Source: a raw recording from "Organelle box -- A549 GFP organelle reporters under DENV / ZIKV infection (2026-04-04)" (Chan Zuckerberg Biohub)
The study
Live human lung adenocarcinoma cells (A549), each well carrying one GFP-tagged organelle marker, were imaged in 3D on a spinning-disk confocal in uninfected, dengue-infected and Zika-infected wells. For this marker there is one well per condition and nine fields per well; fields may overlap and are not independent replicates.

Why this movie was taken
It is one field of the dengue well (D2), part of a systematic collection and not chosen for what it shows; it may be uneventful. Left panel: GFP-tagged EDC4, a P-body marker, as a maximum projection that may not span the whole cell depth, reduced in size, gamma 0.7, fixed contrast; the brightest parts can saturate. Right panel: label-free phase of the same field, one plane, reconstructed from brightfield. Five frames, at 0, 6, 12, 18 and 24 h after the first; 0.352 µm per pixel. Virus was added a few hours before filming; the dose is not given. No channel reports which cells are infected. Cells can move, divide or detach unseen between frames. Bleaching, drift and focus are not corrected.

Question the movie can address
Over 24 h in the dengue well, do the EDC4-GFP signal and its distribution, and the number and shape of the cells, change or stay the same, and does this differ between cells?

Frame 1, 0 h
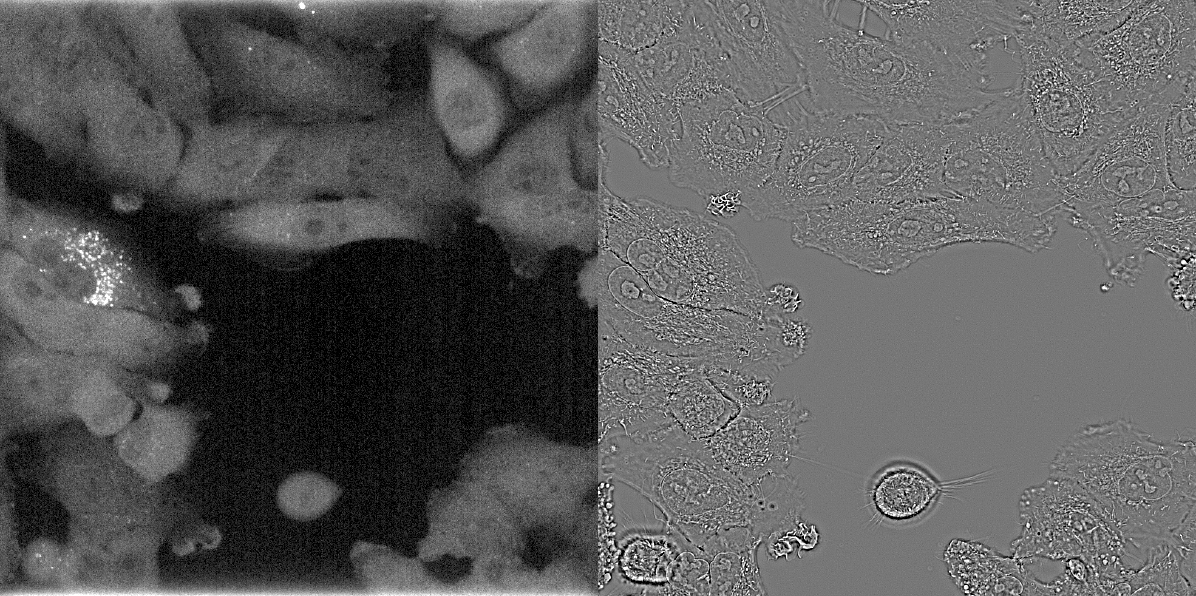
In these A549 epithelial cells, EDC4 should act as a scaffold that joins the decapping enzyme DCP2 to its activator DCP1, promoting 5′ decapping of mRNAs that are then degraded. EDC4, its partners and repressed mRNAs condense into P-bodies, cytoplasmic granules that exchange material with the cytosol. Dengue translates and copies its RNA genome on ER membranes, and in other work flaviviruses have reduced P-bodies or recruited their components, as shown for XRN1 in A549 cells (PMC5309953). This experiment asks whether EDC4 redistributes and whether cells survive over the next 24 h.

At this point, a few hours after virus was added, most cells are spread, in contact and bordering a cell-free gap. Their EDC4-GFP signal is mostly diffuse, with few resolvable granules. It also fills nuclei, sparing round spots that are probably nucleoli; because EDC4 is normally mainly cytoplasmic, some of this haze may be autofluorescence or free tag. One cell beside the gap differs sharply: it packs dozens of bright puncta to one side of two adjoining nuclear outlines, either two nuclei or one lobed nucleus. These could be P-bodies, but the puncta tend to sit on granules refractile enough to see in phase, which fits lysosomes or other dense vesicles holding tagged protein or autofluorescent material at least as well. A lone rounded cell in the gap keeps thin retraction fibres, so it remains anchored; it could be mitotic, poorly spread or stressed. None of these differences identifies infected cells.

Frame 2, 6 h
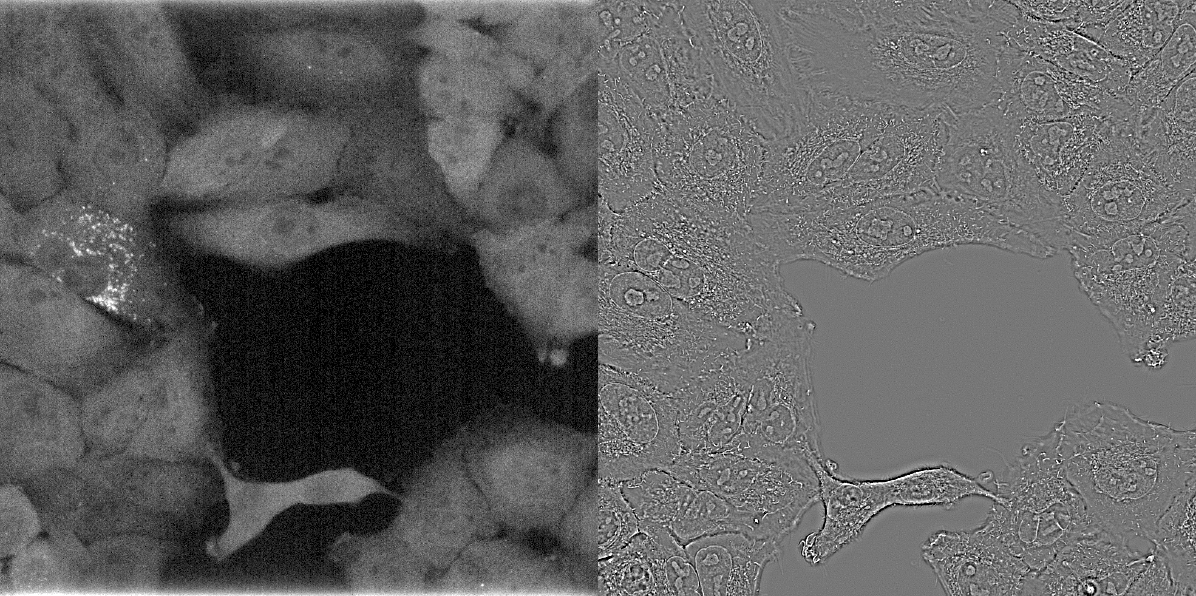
The cells are still spreading and moving, with no visible loss of the monolayer, so infection, if present, has not yet caused obvious cell damage here. Cells on the punctate cell's side of the gap have flattened, joined up and filled a cleft between them. The lone round cell is gone from its place; close by, an elongated body now stretches between the two sides of the gap. It seems to hold two nuclei, one in each half, so the round cell may have been in mitosis, with its two daughters now respreading by actin-driven protrusion and new adhesions. Either way, if this is the same material, the round cell was not dying. Six unseen hours leave open simple respreading beside a neighbour, or arrival of other cells.

EDC4-GFP remains mostly diffuse in nearly all cells, with no general gain of granules. The punctate cell keeps a similar number of granules, now spread more widely around its nuclei, with a dense patch against a neighbour. That rearrangement fits intracellular transport or the cell's change of shape. Their persistence does not separate P-bodies, which can last while exchanging proteins, from lysosomal material.

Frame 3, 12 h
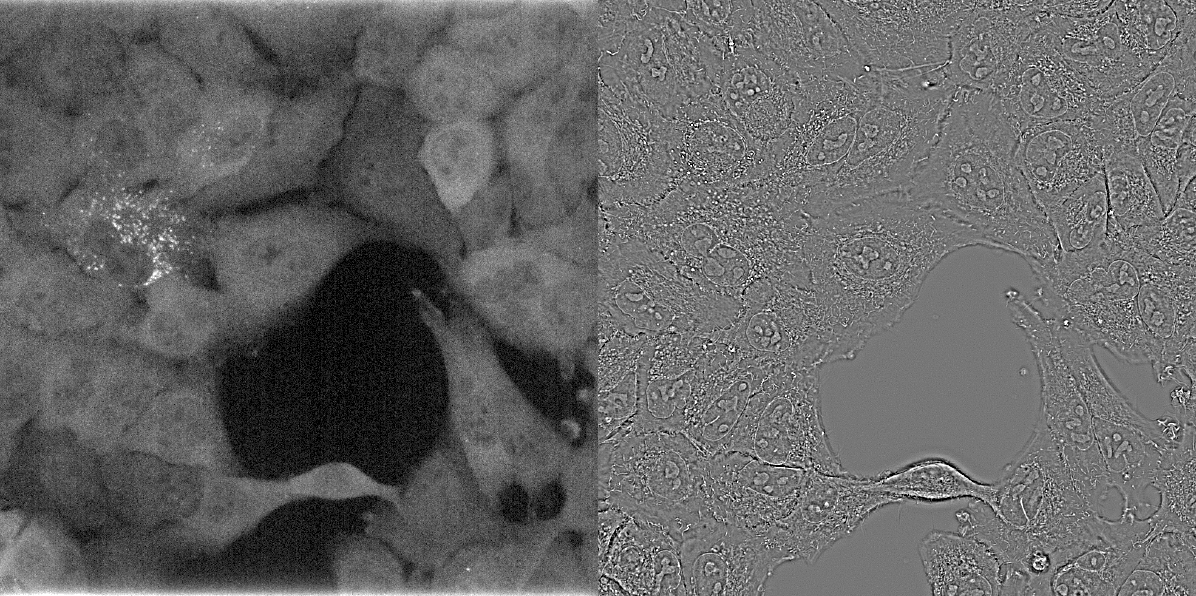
The epithelial cells are closing the gap by collective spreading and migration. The cell above it has flattened into the open space, and two elongated cells now extend along the opposite side, dividing off a smaller opening. This probably combines actin-driven protrusion with traction on new adhesions, helped by the free edge; division may add cells unseen. The bridge has resolved into two cells: one half has flattened among its neighbours, while the other still arches across the gap, drawn out between its attachments and probably under tension. Cells that move and hold contacts like this show no obvious virus-induced damage, though that does not show they are uninfected.

EDC4-GFP stays mostly diffuse, so there is no general P-body assembly. The punctate cell keeps its granules, and more than a dozen fainter puncta now appear in two cells above it, clustered beside each nucleus. They lie beyond the punctate cell's visible border and, like its own granules, tend to sit on phase-visible granules. These neighbours have therefore probably gained signal in granules of their own, or brought such granules into the imaged depth; a very thin overlap by the punctate cell is less likely. The compact, brighter cell across the gap has smooth signal, which could reflect thickness rather than more EDC4.

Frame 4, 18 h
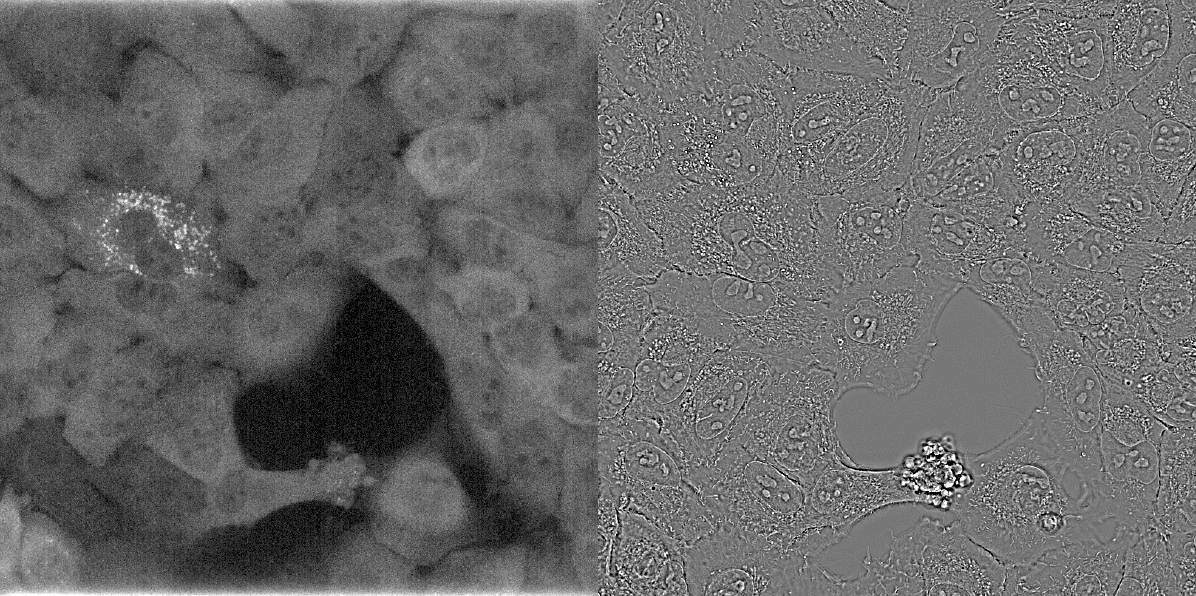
The bridging cell has probably entered apoptosis: where its smooth, drawn-out body lay at 12 h, phase now shows a tight cluster of round blebs still joined to the spread cell that shared the bridge, whose nucleus looks intact. In apoptosis, caspases activate ROCK1, and the contracting actomyosin cortex squeezes out such blebs. EDC4-GFP signal persists in the cluster, so the contents have not fully leaked out. Dengue is one possible cause, but so are failed adhesion or background death, and a cell arriving unseen cannot be excluded.

The surrounding cells look healthy: they have filled the side opening and advanced into the main gap, consistent with continued spreading and migration, perhaps with division. On the other side of the bleb cluster, a cell has become more compact and its diffuse signal brighter, which fits a thicker cell.

EDC4-GFP remains diffuse in most cells. The punctate cell now carries its granules in a ring around its nuclear outlines, while nearly all the fainter puncta over its neighbours have gone. Whatever they were, they were a brief change rather than lasting granule assembly: they may have dissolved, been degraded or moved out of the imaged depth.

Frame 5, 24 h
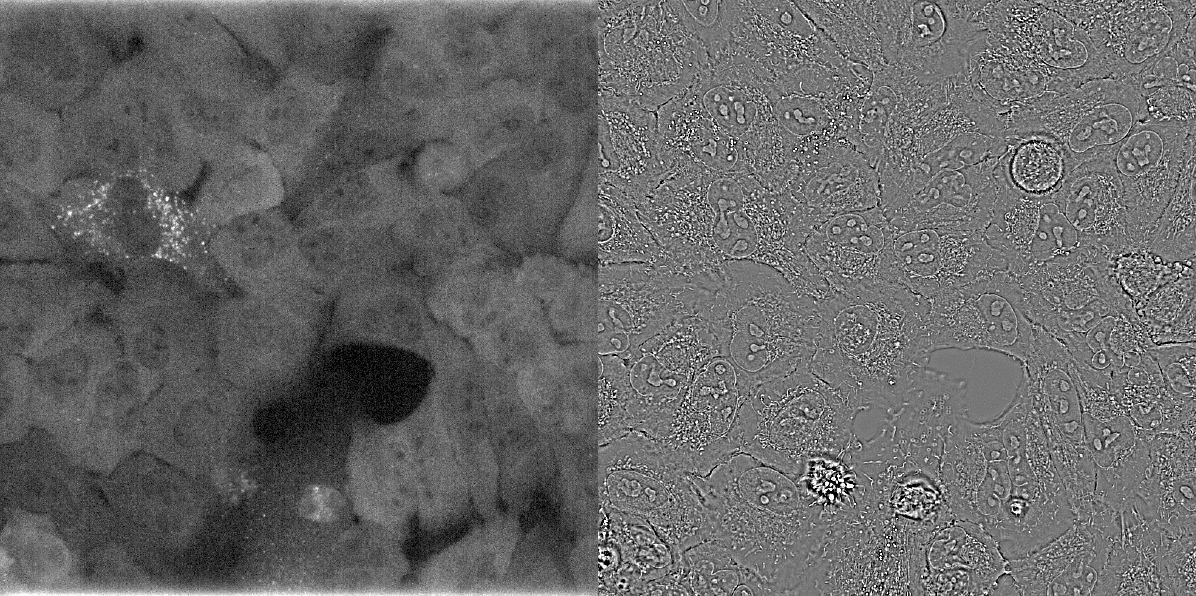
Death near the gap has probably spread to a second cell. The blebbed cluster is gone from its place, and two dense, granular bodies now lie nearby, each about 24 µm across, as large as a whole rounded cell. The rounder one, with bright internal clumps of EDC4-GFP signal, is probably the remains of the blebbed cell. The faint, spiky one sits where its joined partner's nucleus lay at 18 h, and that partner's spread body is gone, so it has probably died or drawn in too, leaving thin retraction fibres. Condensed contents or autofluorescence could explain the clumps, so they need not be P-bodies.

The surviving epithelium keeps closing the gap, filling the lower opening and sending a thin, dim sheet into the main one. The compact cell beside the bleb cluster has given way to two adjoining cells of similar brightness, probably daughters of an unseen division. Farther off, where the compact bright cell seen since 12 h lay, there is now a smooth sphere, so that cell has probably rounded up, most likely for mitosis.

The punctate cell keeps its granules, now flanking both sides of its nuclear outline, while most neighbours remain diffuse. Over 24 h, neither general P-body assembly nor widespread cell loss appears; without an infection marker, dengue's contribution stays unresolved.

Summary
EDC4 normally scaffolds the mRNA-decapping machinery and helps P-bodies condense in the cytoplasm. Here, EDC4-GFP signal stayed mostly diffuse from 0 to 24 h, while one cell kept dozens of puncta, in roughly constant number. Those puncta began on one side of its two nuclear outlines, spread by 6-12 h, formed a ring at 18 h and flanked the nucleus at 24 h. Fainter puncta appeared beside the nuclei of two neighbours at 12 h only. The spread fits transport or changes in cell shape; it does not show that the puncta are P-bodies.

Meanwhile the A549 epithelium closed the gap, with cell-free area falling from about a third of the field to a few per cent, probably through spreading, migration and unseen divisions. A round cell seen in the gap at 0 h probably respread, perhaps after dividing, into the two-nucleus bridge seen at 6 h. One half of the bridge became a blebbed cluster at 18 h, probably through apoptosis, and by 24 h its joined partner was also gone, leaving two compact bodies. Another cell had rounded by then, most likely for mitosis. Elsewhere cells stayed spread and joined, so any infection caused no widespread visible damage.

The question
This movie answers partly. All five frames show mostly diffuse EDC4-GFP signal without general granule assembly, and one persistently punctate cell whose granules redistribute. The haze over cell-covered areas rises slightly to 18 h and then falls by about a tenth, back near its starting level, so there is no net dimming; focus, bleaching and cell thickness could explain such shifts. Fine or weak P-bodies could be missed, so their loss cannot be excluded.

More nuclei are visible at 24 h than at 0 h, and cells cover most of the gap, but division and arrival cannot be separated. Shape differs between cells: most spread, two probably died (12-24 h), and one rounded (24 h). Three uninfected fields close their gaps just as well and stay mostly diffuse. None of them holds a densely punctate cell, while one of two other dengue fields does, but such cells are too rare, with one well per condition, to link them to dengue. With no infection marker, none of these changes can be assigned to the virus.

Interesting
First, the puncta of the persistent cell tend to coincide with refractile granules in phase at all five times, and so do the neighbours' puncta at 12 h. Bright puncta in the punctate cell of another dengue field show no such match. Here the signal may therefore lie in lysosomes or other dense vesicles, with tagged protein or autofluorescence inside, rather than in P-bodies. Confidence is low to moderate, because a dense condensate might also show in phase. Untagged cells, DCP1A staining and a lysosome dye would test this.

Second, a dense round body lies within the cell layer near the bridge at 12 h, with a similar one farther off at 6 h, and within the outline of spread cells at 18 and 24 h. It precedes the blebbing, so it cannot come from that death. It could be an earlier engulfed apoptotic fragment, since epithelial cells can clear dying neighbours, or debris on top. Confidence is low. Membrane and acidification markers in 3D could decide.

Third, the two cells that probably died had shared the bridge, and may have been sisters. Stretching came before the first death and loss of the joined partner came after it, so tension, poor adhesion or inherited damage may have contributed, independently of virus. The sequence is moderately secure, the cause is not. Minute-scale imaging with caspase and dengue reporters, compared with uninfected gaps, would help.

